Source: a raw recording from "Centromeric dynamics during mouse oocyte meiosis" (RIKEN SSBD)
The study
Confocal time-lapses of mouse oocytes in meiosis, on SUMO, PIAS ligases, Sgo2 and PP2A at centromeres, and on centromeric cohesion.

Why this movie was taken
It is one of several oocytes expressing a dominant-negative PIAS fused to a Rec8 fragment and CENP-C, which tethers it to kinetochores. By name, the Rec8 fragment here is non-cleavable (nc); companion movies use a cleavable one. Left panel: fluorescence, maximum projection of 10 planes 2.6 µm apart; green is mNeonGreen on the fusion, magenta is H2B-mCherry (chromosomes). Right panel: transmitted light, middle plane only. The field is 30 µm (0.119 µm per pixel), so only part of the oocyte may be seen. There are 147 frames, about 6.02 min apart, from 0 to 879 min; the stage at the first frame is not recorded. Three frames are missing and black. Jumps of the whole field are probably re-centring of the microscope. Images are smoothed, gamma 0.8, with fixed contrast per channel, so a weak channel can show mostly background. Bleaching is uncorrected. Depth is lost in the projection.
Question the movie was meant to answer (inferred): where is the fusion over time, and how do the chromosomes behave through meiosis when it carries the non-cleavable fragment?

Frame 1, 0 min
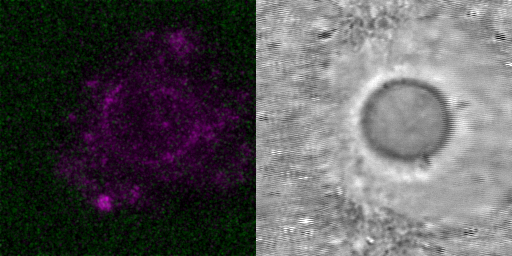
This is a fully grown mouse oocyte still arrested in prophase I. Its intact nucleus, the germinal vesicle, fills much of the field as a smooth area bordered by granular cytoplasm. The dark-rimmed sphere inside it, about 10 µm across, is the nucleolus. H2B-mCherry forms a faint, patchy ring around it, with brighter clumps farther out, so the chromatin is uncondensed and wraps the nucleolus, an arrangement that in other work marks oocytes competent to resume meiosis. The weak signal probably means little tagged histone has been made or incorporated yet.

After release from arrest, the nuclear envelope breaks down, bivalents condense and a spindle aligns them. In normal anaphase I, separase cleaves Rec8 cohesin along the arms and homologues part; Sgo2–PP2A protects centromeric Rec8, holding sister chromatids together until meiosis II.

The fusion brings a dominant-negative PIAS to kinetochores through CENP-C, presumably to disturb local SUMOylation, and carries a Rec8 fragment that separase should not cut. It should therefore stay joined through anaphase, whereas a cleavable version could release PIAS. Its mNeonGreen shows no centromeric spots above background, so the fusion is either not yet expressed or too faint to detect. Chromosome behaviour has yet to be tested.

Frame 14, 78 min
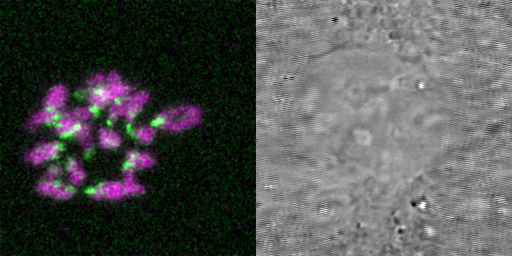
The oocyte has resumed meiosis and entered prometaphase I. The germinal vesicle and its nucleolus were still intact at 30 min. By 36 min the nucleolus had shrunk and roughened as chromatin drew into strands around it, and by 42 min only a small remnant was left and the nuclear border was no longer clear. The envelope has therefore probably broken down at about 36–42 min, as expected when CDK1 is activated, although a smooth, organelle-poor zone still marks the former nucleus.

H2B-mCherry then resolves into compact bivalents, brighter mainly because the chromatin is packed, perhaps also from new tagged histone. The fusion, undetectable at 36 min, is faint at 42 min and clear by 48 min at chromosome ends, where telocentric mouse chromosomes carry their centromeres, so CENP-C targeting works. In four other oocytes of this dataset, whose nuclei collapsed at about 18 to 90 min, the fusion also appeared within about 6–12 min of collapse. Loading thus follows breakdown rather than time in the dish, which favours access to centromeres, or a change in binding at that stage, over slow synthesis alone.

By 78 min the bivalents have spread into a loose ring, many with centromeres inward. In other mouse oocytes this reflects chromosomes arranging around a microtubule mass, unlabelled here. Some fusion spots are elongated, possibly from pulling on kinetochores, or from movement during the scan.

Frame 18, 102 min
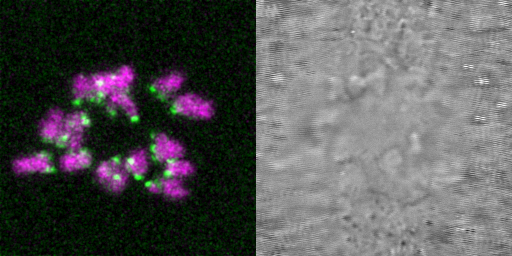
The oocyte is still in prometaphase I, and its bivalents have been pushed outward into an open ring around a chromosome-free centre. One bivalent still lay in the middle at 84 min. By 96 min the centre was clear, and at 102 min the ring is wider and more hollow. Most fusion-marked centromeres face inward. In other mouse oocytes this "prometaphase belt" forms as chromosomes are carried to the surface of a growing microtubule mass, so unlabelled microtubules probably fill the gap here.

Several bivalents carry two fusion spots on the same inward side, presumably the two homologues' kinetochores; around 96 min one had two inward-pointing arms, each tipped by a spot. This suggests they have not yet bi-oriented, although the projection hides tilt. Bivalents remain intact, as expected this early whatever the Rec8 fragment.

The curved border of the former nucleus fades from about 90 min, probably as leftover envelope membrane disperses, while organelles still largely stay out of the central zone.

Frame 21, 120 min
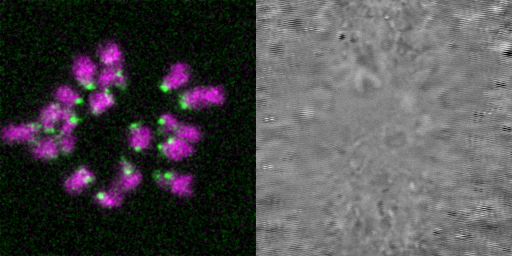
The oocyte stays in prometaphase I while its ring of bivalents keeps widening, from roughly 23 to at least 26 µm at its longest, with one bivalent now at the field edge. The crowded cluster on one side also loosens into separate bivalents between 108 and 120 min. The likely driver is continued growth of the unlabelled microtubule mass, carrying chromosomes outward on its surface.

Most fusion-marked centromeres still point inward, and several bivalents keep paired spots on one side, so stable bi-orientation is not yet general. One bivalent has moved inside the ring by 120 min and shows spots at opposite ends. It could be an early bi-oriented bivalent, or one lying over the mass and seen through the projection; a single frame cannot decide.

The fusion remains confined to centromeres and no bivalent visibly splits, so chromosomes carrying it still move and spread. Cohesin cleavage remains untested.

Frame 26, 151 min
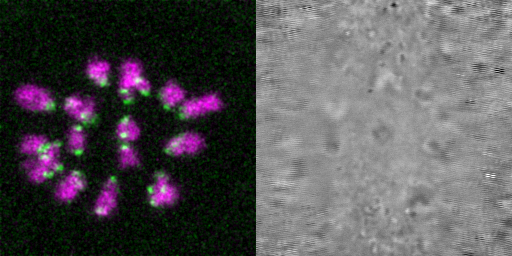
The oocyte remains in prometaphase I, but expansion of the bivalent ring has stalled and reorganisation inside it dominates. Its longest span is now about 24 µm, no wider than at 120 min, while the crowded side of the ring opens further and a second bivalent moves a few micrometres inward to join the one already central. Unlabelled microtubules and their motors are probably redistributing chromosomes over the mass.

The central bivalent kept fusion spots at opposite ends through 132 min, lost that appearance at 138 min, then regained a similar one, so attachment is probably unstable or the bivalent is turning. By 151 min an inner bivalent beside it and one at the ring's edge also show opposed spots, along roughly the same axis. This may be early bi-orientation along an emerging spindle axis, but most centromeres still face inward.

The inward-moving bivalent had seemed joined to its neighbour; each carries two spots by 138 min, suggesting overlapping bivalents parting rather than homologues separating.

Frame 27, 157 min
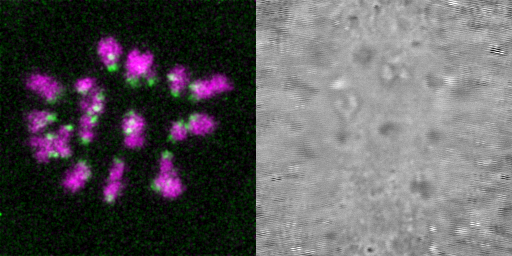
The oocyte is still in prometaphase I, with its ring unchanged at about 24 µm long, while individual bivalents turn and shift along it. The field moved as a whole, so only relative changes count. A body on the lower rim now reaches inward with a thin, centromere-tipped extension, lengthening from roughly 4 to over 5 µm. It could be one bivalent whose kinetochore is pulled by microtubules while cohesion resists, or two bivalents overlapping in the projection, and this frame cannot decide.

The central chromatin instead compacts from two lobes into one body, and its fusion spots sit mainly toward one end, so any bi-orientation there was not stable, or two bivalents now overlap. The inner bivalent beside it and the rim bivalent at the bottom keep opposed spots along their shared axis, which modestly supports early bi-orientation.

One long rim body resolves into two, with spots at their junction and on the inner one's far side. Two overlapping bivalents parting seems likelier than homologues separating, since there is no synchronous split elsewhere.

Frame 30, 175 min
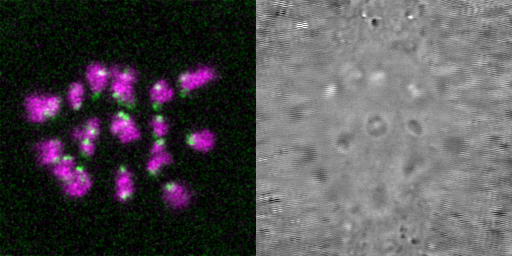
The oocyte is still in prometaphase I, but its ring is now filling in and contracting, from about 24 to 22–23 µm at its longest, as bivalents move inward and turn toward a common axis. One pair shows this best. The body on the lower rim with the thin extension proves to be two overlapping bivalents: by 163 min an elongated bivalent with fusion spots at both ends was separating from a rounder neighbour, and by 175 min it had moved inward while the neighbour stayed behind. Next to it, the inner member of the pair that parted at 157 min turned parallel and also carries a spot at each end, so it is probably a whole bivalent rather than a separated homologue.

Two bivalents on the opposite rim now show similarly opposed spots, as the bottom one still does, consistent with microtubules establishing bi-orientation along an emerging spindle axis. It is incomplete: the central body's spots have returned to one end, and those at the far side still face inward. No synchronous homologue separation is visible.

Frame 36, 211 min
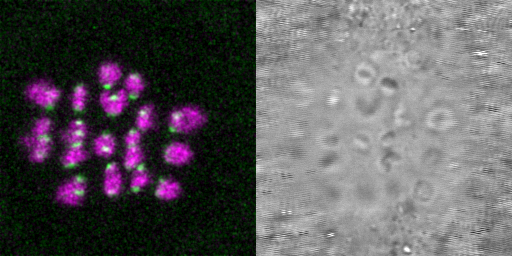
The oocyte is still in prometaphase I, and more of its bivalents are bi-orienting along a common axis, although they have not congressed into a plate. By 211 min several inner bivalents lie roughly parallel, many with fusion-marked centromeres at opposite ends, including a column stacked end to end. Microtubules from an organising spindle are probably pulling homologous kinetochores apart while arm cohesion resists. The group hardly narrows, staying about 22 µm across, with 17 µm along that axis.

The central body was two overlapping bivalents: they parted by 181 min, and one moved sideways into the neighbouring cluster by 187 min. Its one-sided spots therefore need not mean that a bi-oriented attachment had failed there. A V-shaped pair nearby separated by 211 min, each member with spots at both ends, so homologues have not split.

Several outer bivalents keep both spots on one side and shift along the rim, suggesting attachment lags there. The non-cleavable fragment remains untested before anaphase.

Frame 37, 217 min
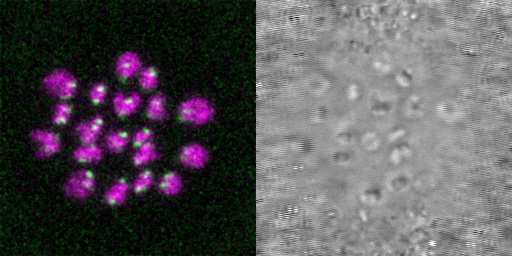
The oocyte remains in prometaphase I, and the axis along which its bivalents bi-orient is tilting as a unit. Many inner bivalents that stood upright at 211 min now lean the same way by roughly 20–30°, still with fusion spots at opposite ends. Because the lean is shared and the group's outline turns much less, unlabelled microtubules of the organising spindle are probably reorienting, rather than kinetochores detaching one by one. The group stays about 21–22 µm across, so there is still no congression.

On the left rim, an elongated body has resolved into two, and the freed upper member carries spots at both ends, so overlapping bivalents have parted. About 19 bodies are now distinguishable, one perhaps two overlapped, close to the 20 bivalents of a mouse oocyte and evidence that homologues remain joined.

Bi-orientation is still incomplete: large outer bivalents keep both spots on one side, and one in the inner column has turned nearly crosswise.

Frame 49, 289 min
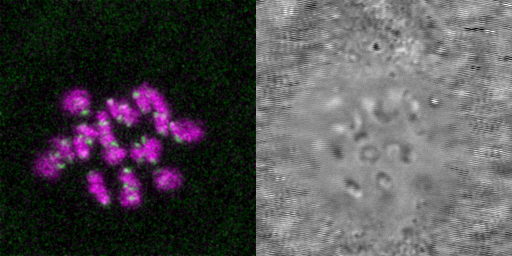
The oocyte appears to be in late prometaphase I, its bivalents beginning to congress but not yet forming a plate. The group shortens from about 18 to 15 µm along the rough direction of bi-orientation, while its width changes less, from about 22 to 20 µm. A lower rim bivalent also travels some 3–4 µm toward the middle level between 253 and 277 min, probably carried by kinetochore motors or sliding microtubules.

Many inner bivalents become longer, with fusion-marked centromeres protruding at opposite ends, which suggests kinetochore tension resisted by arm cohesion. Their axis is not fixed: they stand more upright by about 241 min, and several then lean the opposite way, so the tilt at 217 min was one swing of a probably still-mobile spindle.

Several large, outlying bivalents still have centromeres mainly facing inward, so attachment remains uneven. The arched chain and the thick lower body are best read as overlapping bivalents, since neighbours were seen coming together. There is no coordinated homologue separation.

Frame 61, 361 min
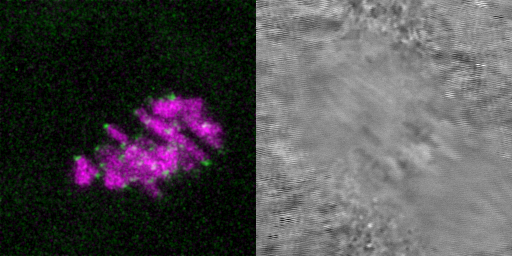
The oocyte is now reaching metaphase I: its bivalents have congressed into a broad, still ragged plate on what looks like an established bipolar spindle. Outliers joined one after another. The lower round bivalent moved in by about 325 min and the upper one by about 331–337 min, each shifting roughly 3–4 µm relative to the group. The last, at the plate's side, has drawn close by 361 min but still lies just outside, and appears to carry fusion spots at opposite ends.

The group shortens from about 15 to 10 µm along the bi-orientation axis but stays about 18–19 µm wide. Bivalents become parallel, many with fusion spots toward opposite faces and some with thin, centromere-tipped ends, suggesting kinetochore tension resisted by intact cohesion. Transmitted light supports this: streaks parallel to the bivalents, probably microtubule bundles, appear as the organelle-poor zone elongates along that axis, which still tilts.

Narrowing argues against anaphase. The fusion has not prevented congression, and the non-cleavable fragment remains untested.

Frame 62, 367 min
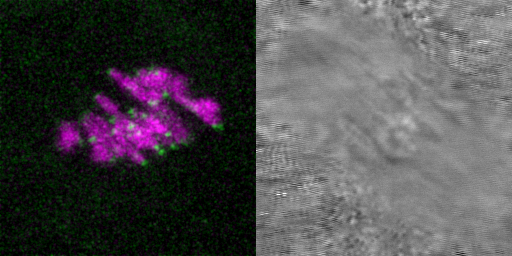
The oocyte is still settling into metaphase I, and its plate is not yet stable. Apart from a shift of the whole field, most bivalents hold their positions, but bodies at one end of the plate move along the bi-orientation axis in opposite directions, by roughly 2 µm relative to the rest. One now reaches toward one pole as a tapered arm. The other bulges toward the opposite pole with a fusion spot at its leading end, and a thin bridge of chromatin links it to the plate, either because one bivalent is stretched or because two overlap in the projection. Uneven kinetochore pulling or oscillation on the spindle is the likeliest cause; with no general split, this is not anaphase.

Several fusion-marked centromeres now form a row along one face of the plate, and spindle-like streaks run parallel to the bivalents, both supporting bi-orientation.

The side bivalent still lies just outside the plate across a narrow gap, and its opposed spots are no longer clear, so its attachment may not be settled.

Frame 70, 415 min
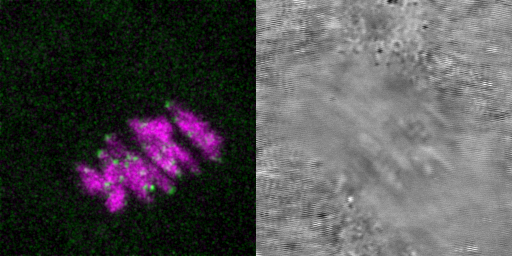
The oocyte is in metaphase I or close to it: its last outlying bivalent has joined, and the plate is turning more squarely across the spindle. The side bivalent came into contact with its neighbours in the projection between 373 and 391 min and lay within the plate by 409 min. The bivalents keep roughly the same slant, parallel to the spindle-like streaks in transmitted light, but their row swings toward the perpendicular and shortens from about 19 to 16–17 µm. Balanced pulling on opposed kinetochores is the likely cause.

The group looked thicker and more fan-shaped at 385–397 min, then returned to about 10 µm deep, probably because the plate tilted in the projection. The gaps now visible run along the spindle axis, so they separate neighbouring bivalents, not homologues; this is not anaphase. The long body at one end carries spots at both tips and may be two overlapping bivalents.

The body that bulged from the plate's end at 367 min looks like a distinct bivalent by 373 min, with spots at both ends, so its bridge to the plate was probably overlap.

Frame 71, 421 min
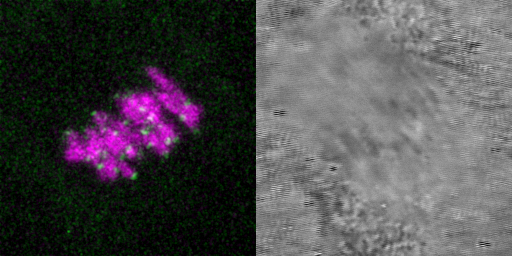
The oocyte stays at metaphase I or close to it: individual bivalents are still adjusting within a plate whose overall geometry holds. The whole field has shifted, but the bivalents keep their slant, spanning about 16 µm across the spindle and 10 µm along it, with no advance toward anaphase.

The long body at one end of the plate now shows a thin arm reaching toward one pole and lying slightly offset from a thicker part. This supports the earlier reading of two overlapping bivalents, probably sliding past each other, though one strongly stretched bivalent remains possible. Next to it, the central mass looks more two-lobed along the spindle axis. Several fusion-marked centromeres lie at the junction of the lobes rather than leading outward, so neighbouring bivalents turning or overlapping fit better than homologues parting.

On the other side, the gaps between bivalents have partly closed, perhaps by slight tilting in the projection. The fusion still marks centromeres, and the non-cleavable fragment remains untested.

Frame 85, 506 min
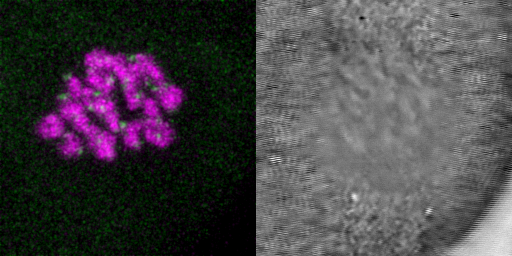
The oocyte remains in metaphase I or close to it, and its plate has opened into a looser array without anaphase. The bivalents stay as slanted rods parallel to the spindle-like streaks, but the array already loosens slightly from about 439 min, and from 470–476 min gaps widen clearly. Its short dimension grows from about 10 to 14 µm by 476 min and peaks near 15 µm at 488–500 min, while its width stays near 17–18 µm. The spindle has probably tilted, so the projection shows the plate more face-on; the rounder organelle-poor zone fits, though partial loss of alignment is possible. Homologues have not formed two receding sets, and the number of bodies has not obviously doubled.

The thin arm, tipped by a fusion spot at 452 min, has drawn in by 476 min, so its extension was temporary.

The oocyte's edge enters the field from about 476 min and lies about 17–20 µm from the centre of the array, versus at least 21 µm before in that direction, possibly early spindle migration, which in other mouse oocytes is actin-driven. Centromeric fusion looks fainter, perhaps from bleaching or depth.

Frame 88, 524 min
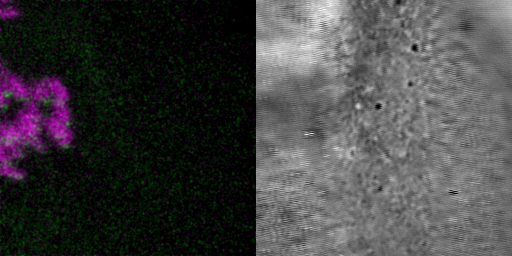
The oocyte has probably entered anaphase I. At 512 min its bivalents still form one array of slanted rods, about 16 µm across. By 518 min the chromatin spans more than 20 µm and has broken into an upper and a lower group, roughly along the former spindle axis, with elongated bodies strung between them. By 524 min a gap of about 5 µm has opened, and the groups appear some 4–5 µm farther apart. Several fusion-marked centromeres lie on the lower group's outer edge at 518 min, as expected if they lead toward a pole.

The likely trigger is APC/C activation releasing separase to cut arm Rec8; the bodies in between may be late-separating homologues. If so, the kinetochore-tethered non-cleavable fragment has not blocked this step, and the fusion still marks centromeres afterward.

The field shift leaves both groups cropped, so chromosomes cannot be counted, and oocyte rotation or scattering of the array remains possible.

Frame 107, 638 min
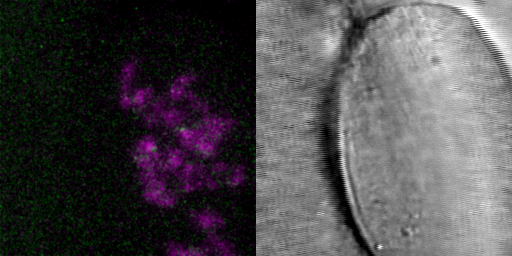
The oocyte has most likely completed anaphase I and extruded its first polar body, though most of the segregation was missed because no chromosomes were in the field from 536 to about 608 min. A rounded body with its own border, out of focus in transmitted light, already overlies the oocyte at 524–542 min. A sliver of chromatin still lies within its border at 530 min, and chromosomes come back into view within such a body at 614 min. Extrusion was therefore probably under way within about 20 min of anaphase onset, and the oocyte later turned or shifted so that the polar body came into the focal plane.

By 620 min two chromatin populations lie at least 16 µm apart, one only as a sliver at the field edge and the other loose within a curved boundary. By 626–638 min a sharp membrane encloses the loose set in a smooth compartment at least 20 µm wide, probably the polar body. The cropped chromatin would then be the oocyte's set, but too little shows to tell how it is arranged.

Two enclosed populations support anaphase at 518–524 min over simple rotation, so a kinetochore-tethered non-cleavable fragment did not stop the meiosis I division; separase probably cut endogenous Rec8. The loose chromosomes are strewn over about 25 µm, perhaps because they lack a stable spindle. A few faint centromeric fusion spots persist on them. Cropping prevents counting, so whether sister chromatids stayed paired is unresolved.

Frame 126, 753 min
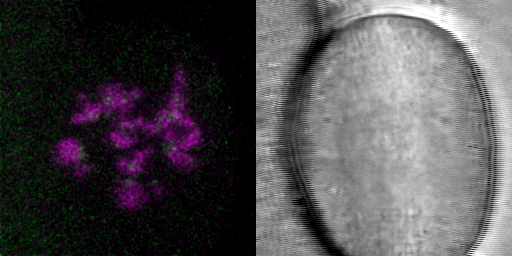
The oocyte's presumed first polar body persists as a separate compartment, but its chromosomes fail to hold any stable arrangement. They form a denser core about 10 µm across at 656–674 min, with a few outliers, loosen into a column by 698 min and are strewn over nearly 30 µm by 716–735 min. By 753 min the visible ones lie within about 17 µm as clumps and single bodies, with no plate or two poleward sets. Faint streaks run along the compartment's long axis at about 662–704 min, the direction in which the chromosomes line up, and are no longer clear at 753 min. They may be microtubule bundles, which would mean that a spindle-like array forms there but does not last; rotation and cropping may exaggerate the changes. The chromosomes stay condensed, with no sign of a nucleus forming.

The compartment is about 23 µm wide and at least 29 µm long. In other mouse oocytes a normal first polar body is about 41–43% as wide as its oocyte, and only those above 50% count as enlarged [PMC7341875]. For an oocyte about 70–75 µm across, not measurable here, 29 µm falls within the normal range, so the division appears suitably asymmetric.

Faint fusion signal beside some chromosomes suggests that it remains at centromeres. The presumed oocyte set is out of view, so metaphase II and sister cohesion cannot be assessed.

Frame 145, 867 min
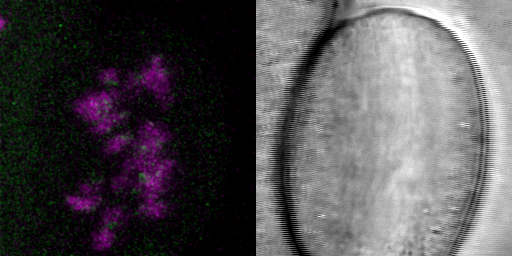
The chromosomes in the presumed polar body stay condensed but still cannot organise into a plate or two poleward sets. They separate into scattered bodies at 789 min, partly regroup by 831 min, form a slanted band by 849 min and lie in a loose column over 20 µm long by 867 min. No oriented streaks are evident among them at about 795–831 min, but faint ones along the long axis return by 861–867 min as the column forms. If these are microtubules, the array is intermittent rather than a lasting bipolar spindle, though turning of the compartment could contribute. No nucleus forms.

Faint fusion spots remain beside some chromosomes. At 789 min one V-shaped body has spots near its vertex, as expected for telocentric sister chromatids joined only at their centromeres; two overlapping chromosomes could look alike. Smaller bodies nearby may be single chromatids or chromosomes seen end-on, so cohesion remains unresolved.

At 807–831 min the compartment's whole outline is visible, about 23 by 29 µm, confirming a closed body of ordinary polar-body size. Chromatin outside it, seen at 771–783 and 837–867 min, probably belongs to the oocyte's set and supports two separate populations, but too little is visible to judge metaphase II.

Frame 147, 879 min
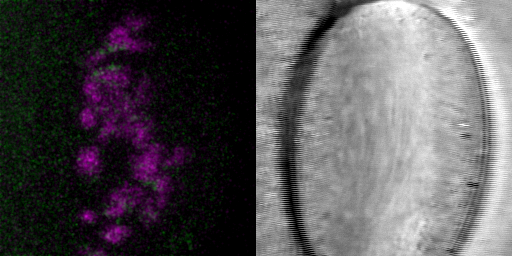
The chromosomes in the presumed polar body end the movie condensed and still scattered, with no plate, no two poleward sets and no nucleus. Their loose column lengthens from about 23 to at least 27 µm, reaching the lower field edge, while small rounded bodies about 1.5–3 µm across stand apart along it. These may be single chromatids or chromosomes seen end-on, so sister cohesion stays unresolved.

Fine streaks along the compartment's long axis, faint at 867 min, are clearer now than at any earlier time in this compartment and overlie the chromosomes. Resembling those at metaphase I, they are probably microtubule bundles. Microtubules may thus be present, even in a spindle-like array, whenever the chromosomes form a column, but fail to align them. Poor attachment, prematurely separated sisters or the usual decline of a polar body could explain that.

A few weak fusion spots persist beside chromatin. The tethered non-cleavable fragment therefore probably did not block the first division, but its effect on meiosis II in the oocyte cannot be judged, because that set remains out of view.

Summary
This mouse oocyte resumed meiosis and most likely completed the first division. Its germinal vesicle was intact to 30 min and collapsed by about 42 min. The fusion was faint at 42 min and clear on centromeres by 48 min. Bivalents spread into a ring (78–157 min), presumably carried on a growing microtubule mass that was unlabelled. From about 175 min more of them showed centromeres at opposite ends along a shared but shifting axis, as expected when microtubules pull homologous kinetochores apart against arm cohesion. They congressed between 289 and 361 min, and the last outlier joined by 409 min. The plate loosened or tilted, most clearly from 470–476 min, and chromatin split into two groups at 518–524 min. Separase cutting endogenous arm Rec8 is the probable cause. Segregation then passed out of view, but a rounded body, presumably the polar body, already overlay the oocyte by 524–542 min, and from 626 min a sharp membrane enclosed one chromosome set. Those chromosomes stayed condensed and unaligned to 879 min.

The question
The movie answers this partly. The fusion was undetectable at 0–36 min, marked centromeres from 42–48 min through metaphase I and at anaphase onset (518 min), and persisted as faint spots to 879 min. Companion oocytes make this more telling. In two others with the non-cleavable fragment, whose oocyte set stayed in view, roughly half of the late metaphase I spot signal above background remained at the end. In one with the cleavable fragment it fell to about a tenth, though over an hour or more after anaphase. Persistence therefore fits a non-cleavable link, but oocytes are few and bleaching and depth are uncorrected. Bivalents bi-oriented, congressed and probably separated at 518–524 min, and two companions with the non-cleavable fragment also divided, so the fusion did not block the first division. Cropping, and the chromosomes' absence at 536–608 min, hide segregation accuracy. Sister cohesion and the oocyte's own meiosis II are unresolved. No uninjected control is available.

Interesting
First, the fusion loads as the nucleus collapses, not at a fixed time. In five oocytes with collapse at about 18 to 90 min, spots appeared within about 12 min of it. Exclusion from the nucleus or a stage-dependent change in CENP-C binding could explain this; confidence in the timing is high, in the cause low. Adding a nuclear-import signal, or expressing the fusion during prolonged arrest, would separate them.

Second, the polar body's chromosomes never align, although spindle-like streaks run along its long axis at about 662–704 min and again at 861–879 min. Its size, about 23 by 29 µm, is ordinary for a mouse oocyte [PMC7341875], so no defect in asymmetric division is implied. A cleavable-fragment oocyte also had condensed chromosomes spread in its polar body, so the scatter is probably not specific to this fusion. Chromosome spreads counting chromatids and live tubulin imaging would test attachment and cohesion.

Third, anaphase apparently began from a loose array (506–512 min), with bodies strung between the separating groups at 518 min. A cleavable-fragment oocyte also divided from a loose array, so looseness alone is not a sign of the non-cleavable fragment; a tilted plate could look similar, and confidence is low. Three-dimensional centromere tracking with Mad2 and a securin reporter would show whether the checkpoint was satisfied and whether homologues lagged.

